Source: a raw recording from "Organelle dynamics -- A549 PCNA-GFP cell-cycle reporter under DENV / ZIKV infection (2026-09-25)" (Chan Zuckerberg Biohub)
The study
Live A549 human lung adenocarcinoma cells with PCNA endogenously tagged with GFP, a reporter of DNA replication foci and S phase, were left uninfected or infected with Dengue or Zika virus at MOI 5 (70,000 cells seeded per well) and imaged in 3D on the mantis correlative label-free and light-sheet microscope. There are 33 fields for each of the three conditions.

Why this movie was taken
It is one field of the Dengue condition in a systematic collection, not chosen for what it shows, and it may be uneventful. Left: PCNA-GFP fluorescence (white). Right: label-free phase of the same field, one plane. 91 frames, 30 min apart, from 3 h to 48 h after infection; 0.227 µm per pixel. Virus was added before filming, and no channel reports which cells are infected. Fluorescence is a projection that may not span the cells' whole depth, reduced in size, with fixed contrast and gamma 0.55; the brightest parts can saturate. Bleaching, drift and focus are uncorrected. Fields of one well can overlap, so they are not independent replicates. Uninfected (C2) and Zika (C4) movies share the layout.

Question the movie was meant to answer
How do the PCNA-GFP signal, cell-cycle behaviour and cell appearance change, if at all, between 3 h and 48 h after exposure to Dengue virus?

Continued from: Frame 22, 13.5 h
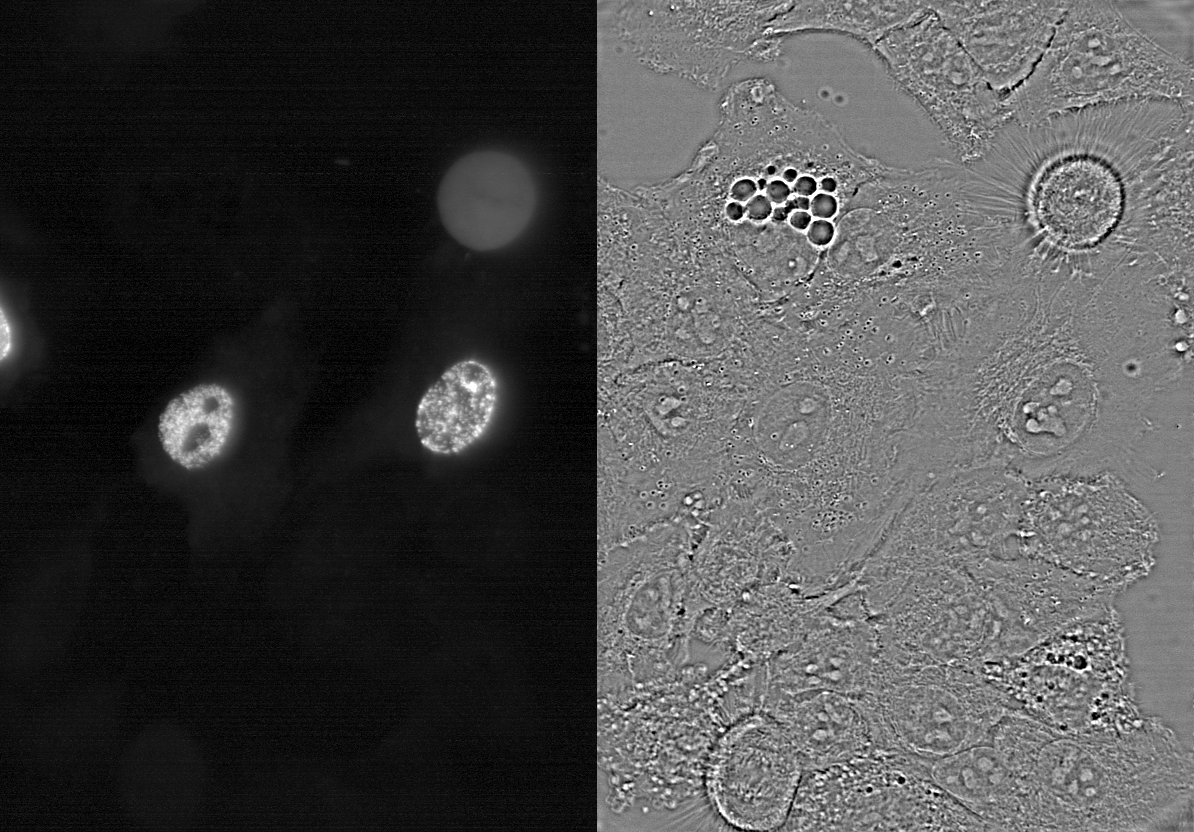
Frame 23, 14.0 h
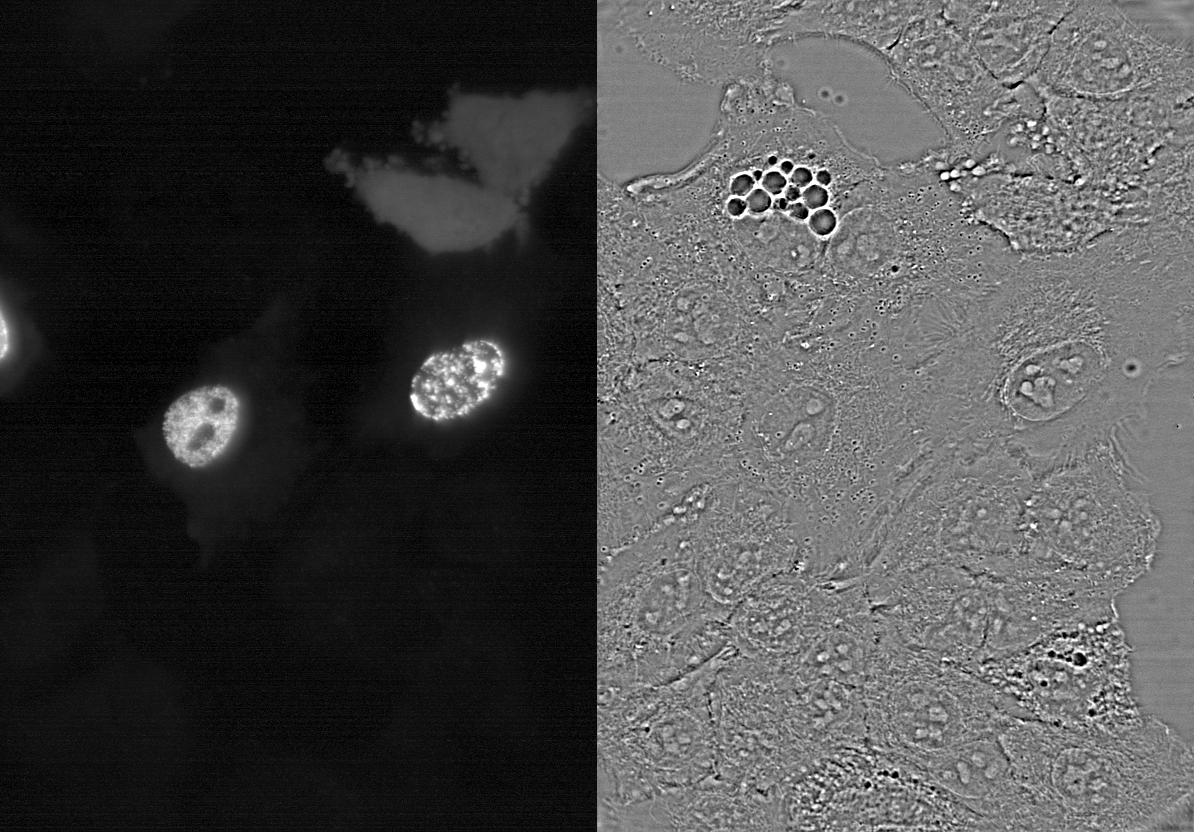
The upper-right cell has divided, within 30 min of the rounded mitotic stage, so its late-S foci, G2 and mitosis form one continuous passage after Dengue exposure. This supports reading the faint dark bar at 13.5 h as a metaphase plate. Its two daughters are already flattening and still meet at a narrow junction, probably around the remaining intercellular bridge. PCNA-GFP fills both evenly, with no distinct nuclei, so they have probably not yet rebuilt enough envelope and import capacity to concentrate it. Small blebs along their edges fit brief cortical contractility as cells respread after cytokinesis, rather than death, since both are spreading.

The right central nucleus moves further into late S: its PCNA gathers into larger, brighter clumps and rim patches with darker nucleoplasm between them, while the nucleus turns and becomes indented. The left central nucleus keeps dense, fine foci, as in early S. The rounded cell at the lower left is gone, replaced by flat cells, so it probably divided, but its daughters cannot be identified securely.

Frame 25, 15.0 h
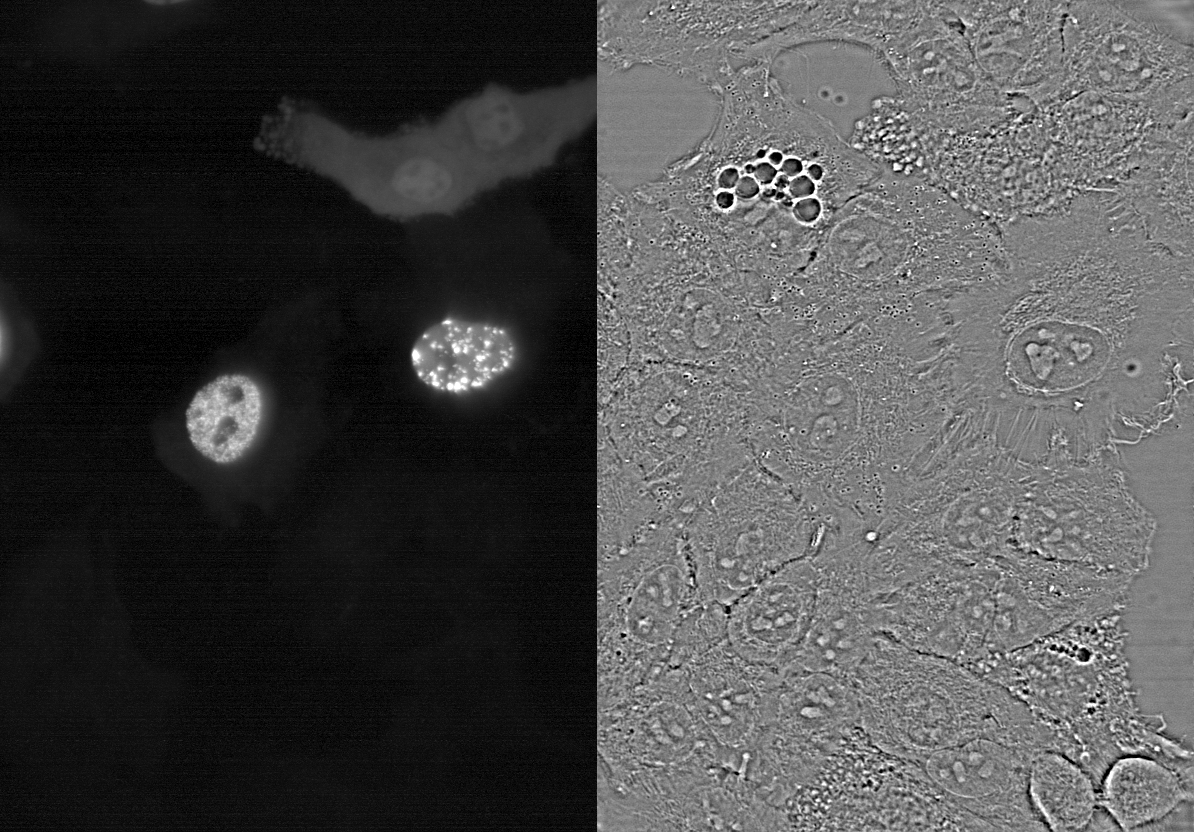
The two upper-right daughters are rebuilding interphase nuclei and entering G1. PCNA-GFP filled them evenly at 14.0 h, but by 14.5 h each has a nucleus slightly brighter than its cytoplasm, and by 15.0 h dark nucleoli stand out inside it. Nuclear envelopes have therefore re-formed and import has resumed, though much of the PCNA is still cytoplasmic. Neither nucleus has replication foci. The left daughter still pushes blebs from its leading end as it elongates, probably because its cortex remains contractile and weakly attached while it respreads.

The right central nucleus is approaching the end of S phase: its crowded clumps resolve into fewer, separate foci against a smoother nucleoplasmic signal, probably as finished forks release their clamps. The left central nucleus keeps fine, dense foci and is still in early S.

At the lower right, a flat, dim cell rounds up by 14.5 h and becomes two rounded daughters joined at a narrow bridge by 15.0 h. Division continues, with no identifiable Dengue effect.

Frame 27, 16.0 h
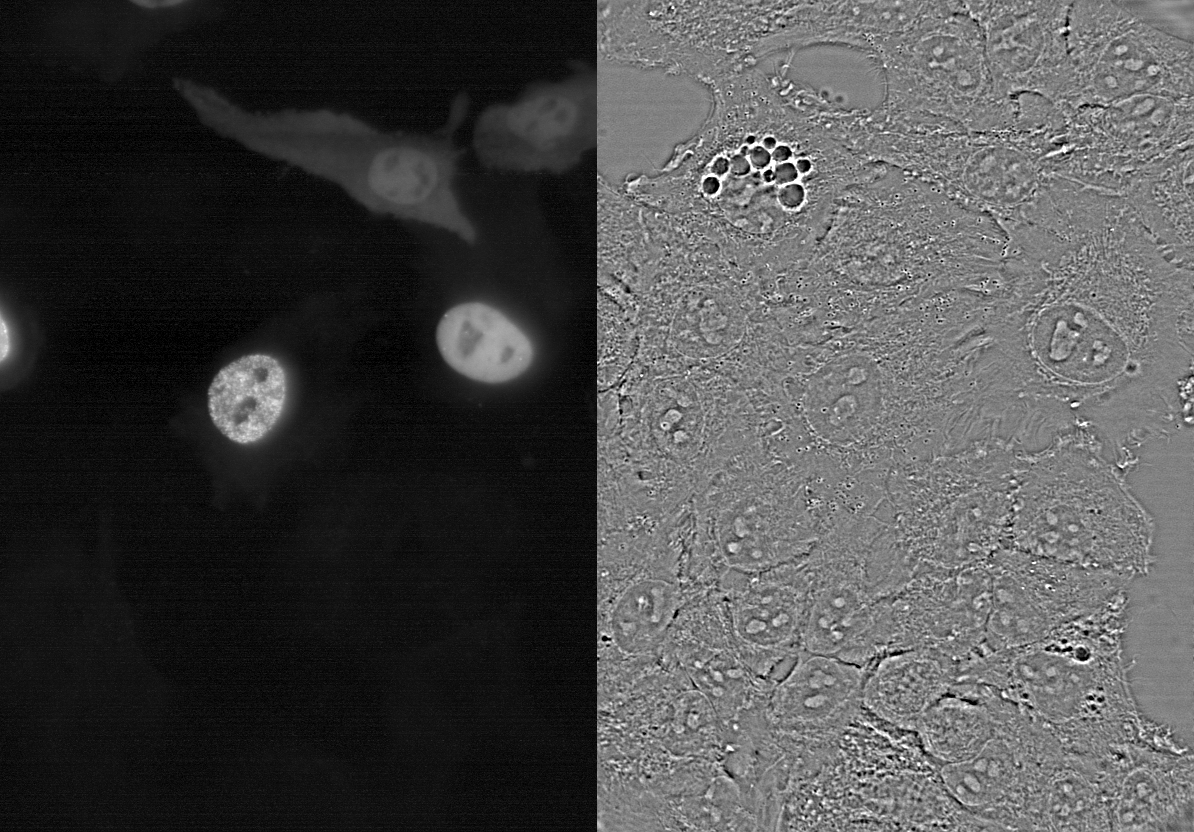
The right central cell finishes S phase and enters G2, the second tagged cell to do so. At 15.0 h its PCNA still sits in bright clumps. By 15.5 h it is almost evenly nucleoplasmic, with only a few specks at the rim, probably the last peripheral heterochromatin to replicate, and these have nearly gone by 16.0 h. Clamp release thus completes within about 30 min, as in the upper-right cell. This cell was replicating for at least 12 h, since its S-phase start was not filmed. Mitosis within roughly 3 h would match the earlier cell.

The left central nucleus keeps fine, dense foci. The upper-right G1 daughters separate, and the left one stops blebbing and elongates with a long, thin extension. Neither has replication foci, and much PCNA remains cytoplasmic.

Among the dim cells, the lower-right daughters flatten, and another cell rounds at 15.5 h, replaced by two adjoining granular daughters by 16.0 h. No Dengue block to cycling is evident.

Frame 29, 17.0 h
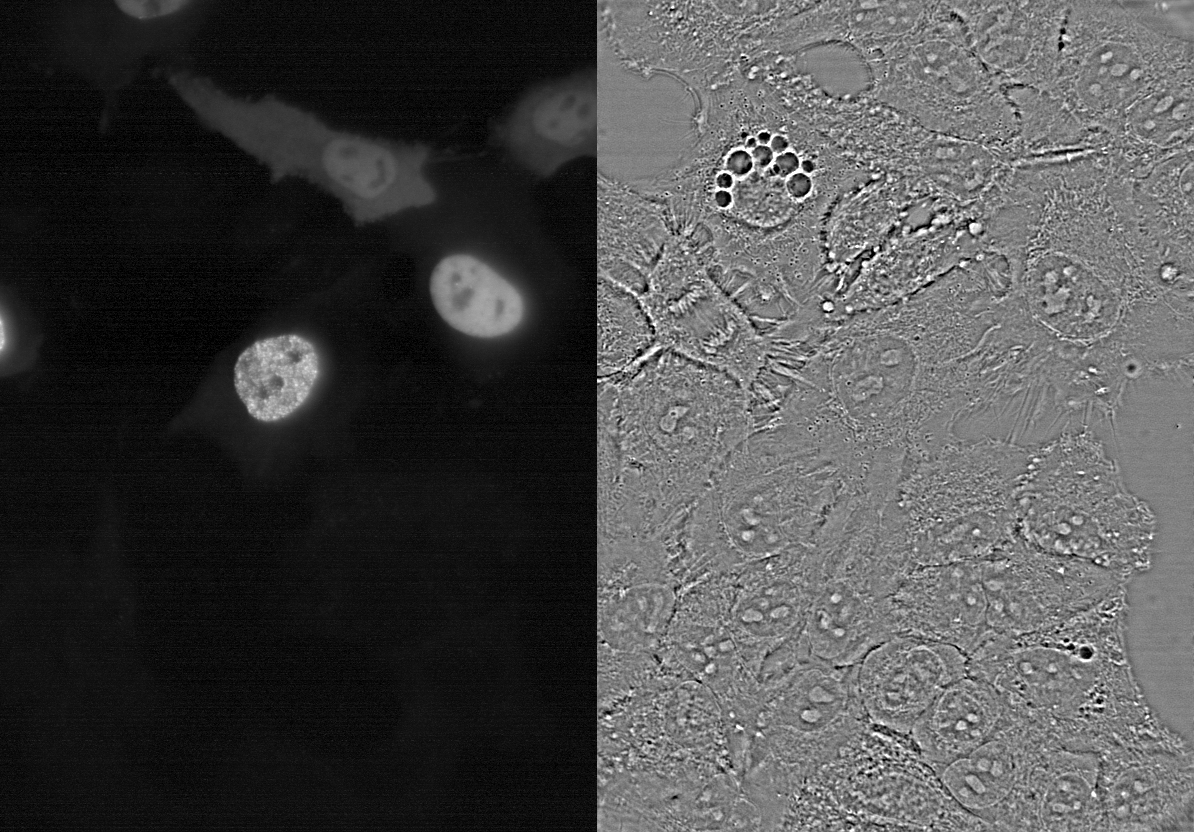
Another dim cell, beside the vacuole-filled one, goes through mitosis. It is flat at 16.0 h. By 16.5 h it is round and held by retraction fibres, with a diagonal bar that is probably its metaphase plate, and by 17.0 h it is replaced by two granular daughters along a similarly oriented cleft. Next to it, another cell has pulled in to a spiky outline. The parallel bands inside may be separating chromosomes, but this is uncertain.

The right central nucleus loses its last specks and stays smooth, supporting G2. Its nucleoli look more divided, but its nucleus is intact. The left central nucleus still replicates, with slightly coarser patches that suggest progress toward mid S.

The upper-right left-hand daughter briefly blebs again, then spreads an angular front. A thin PCNA-GFP strand still reaches its sister, so their separation at 16.0 h may have been incomplete; this could be a remnant bridge or a retraction fibre. The lower-right pair has rebuilt nuclei with clear nucleoli. Cycling continues without an identifiable Dengue effect.

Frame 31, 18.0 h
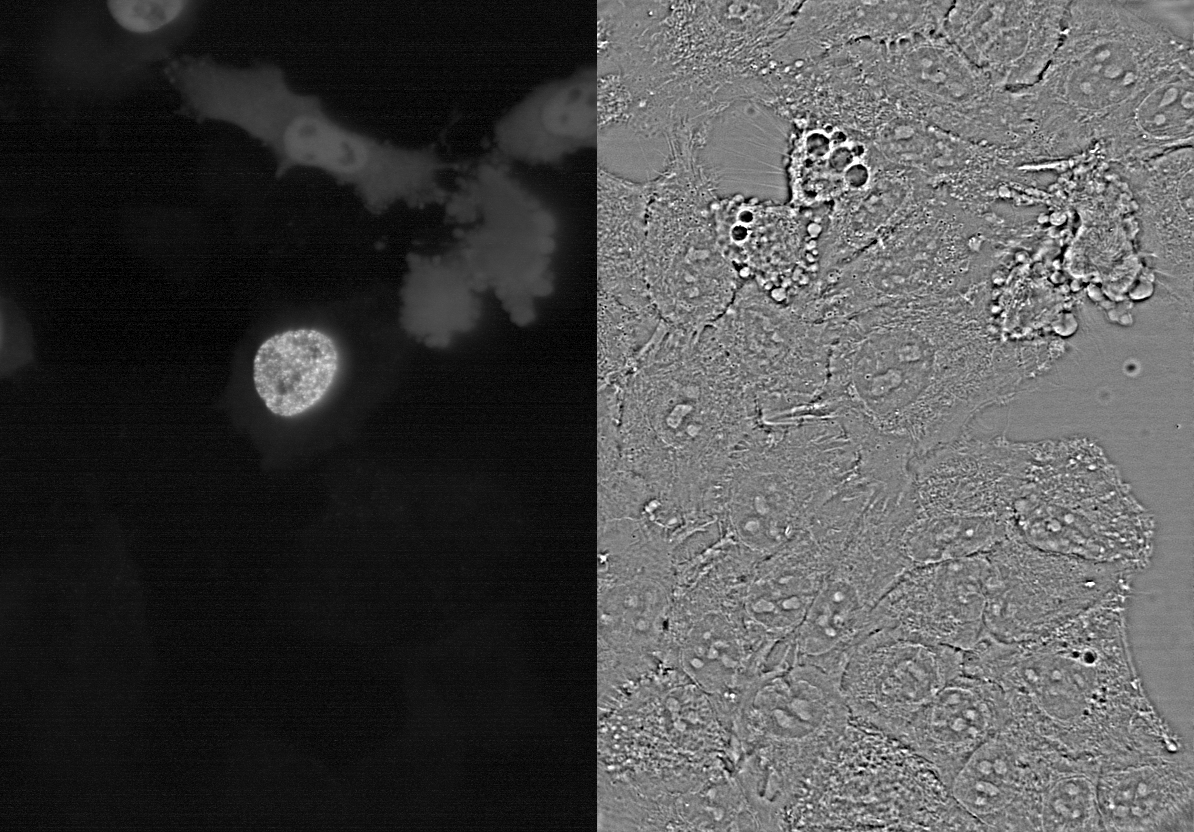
The right central cell goes from G2 through mitosis, the second tagged cell followed from S phase to division. Its nucleus is intact at 17.0 h, but by 17.5 h PCNA-GFP fills an angular cell held by retraction fibres, so the envelope has broken down. By 18.0 h there are two blebbing lobes, probably daughters in or just after cytokinesis. G2 lasted only about 1.5 to 2 h, with no sign of arrest. Their blebbing is more extensive than the earlier pair's, so death is not excluded until they respread and rebuild nuclei.

The vacuole-filled cell also divides: it rounds at 17.5 h and becomes two cells by 18.0 h. Its large vesicles are inherited unequally, most going to one daughter, so this vesicle load did not prevent division.

The left central nucleus is still replicating, with brighter, more separate foci and a clearer rim that suggest mid S. The spiky neighbour has given way to flat cells, making its bands more likely anaphase chromosomes. No Dengue block is evident.

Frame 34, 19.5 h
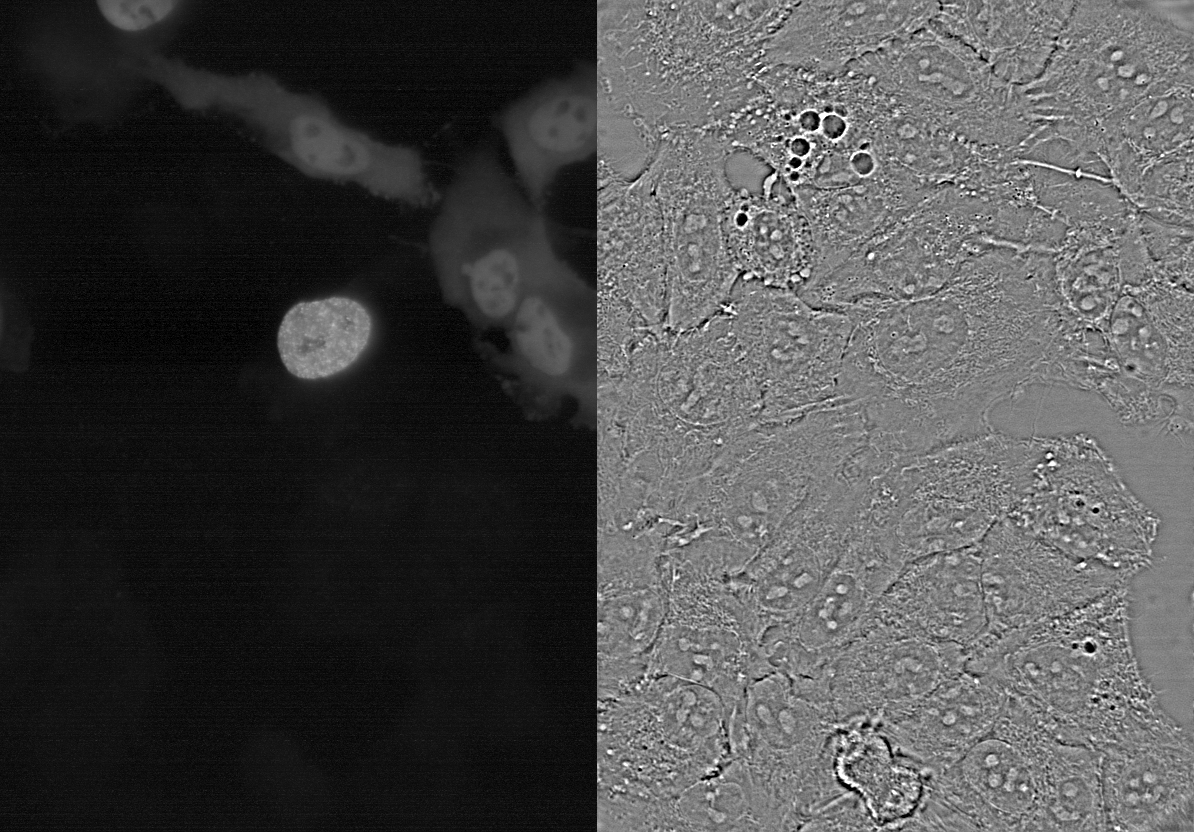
The right central cell has divided successfully, and its two daughters are entering G1. By 18.5 h their blebs are confined to the trailing edge and each has a PCNA-GFP-enriched nucleus. Clear nucleoli and broad lamellae follow by 19.5 h, which argues against the death left open at 18.0 h. Much of the PCNA remains cytoplasmic and neither nucleus has replication foci.

The left central nucleus, about 8 h after its first foci, loses much of its PCNA contrast. Its mesh weakens stepwise from 18.5 h into smoother nucleoplasm with scattered spots and a faint rim. The end of S phase is not the best reading, because the large late-S clumps seen in the other two tagged cells have not appeared. The right central nucleus also lost contrast, less deeply, before coarsening around 4 to 5 h, so passage from early to mid S probably fits better, though a focus change could contribute.

Between the older upper-right sisters, a taut strand with a central bead persists, probably a midbody on an unsevered bridge. That supports incomplete separation at 16.0 h.

The vacuole-rich daughter flattens quickly, while its sister stays compact. At the bottom, a dim granular cell retracts to an irregular, indented shape by 19.5 h, probably in mitosis, though death is possible. No Dengue effect is identifiable.

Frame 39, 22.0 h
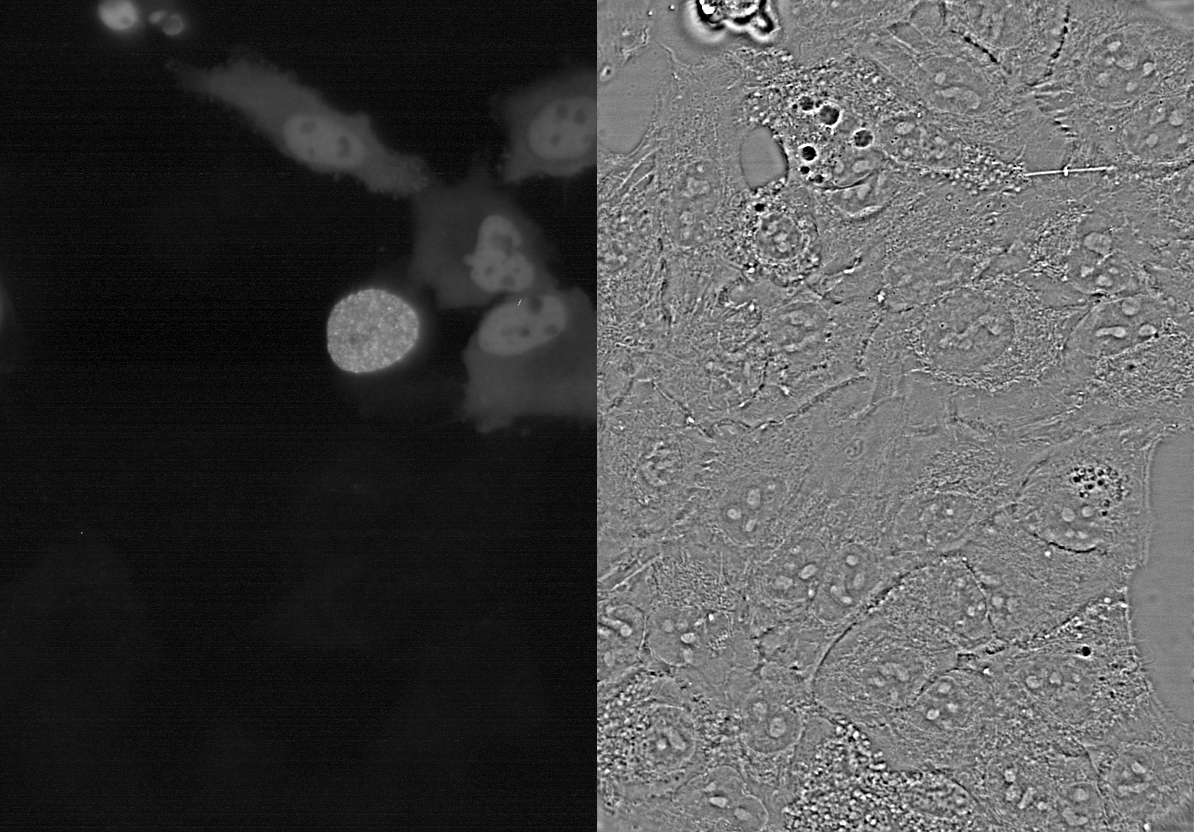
The left central cell is still replicating its DNA. Its PCNA contrast keeps falling to 21.0 h without becoming fully even, then recovers by 22.0 h into many sharper foci, some at the rim. This fits a passage into mid-to-late S, over 10 h after its first foci, though focus may add some of the sharpness.

The right central daughters remain without foci, consistent with G1. One has an increasingly lobed nucleus, probably from folding or uneven reassembly after mitosis. The other extends a ragged lamella into the gap by 21.0 h and withdraws it by 22.0 h. The midbody-bearing bridge between the older sisters persists, about 8 h after they divided.

At the bottom, the irregular cell becomes two granular daughters by 20.0 h, confirming division. At the top edge, another tagged cell, whose smooth nucleus with clear nucleoli had come partly into view, probably becomes the first to die. Bleb-like granules take its place by 20.5 h, followed by a compact PCNA-GFP body at 21.5 h, brighter than the earlier nucleus, with separate fragments by 22.0 h. Mitosis is unlikely, because envelope breakdown dilutes PCNA through the cell instead of concentrating it. The body is only partly in view, and Dengue cannot be assigned as the cause.

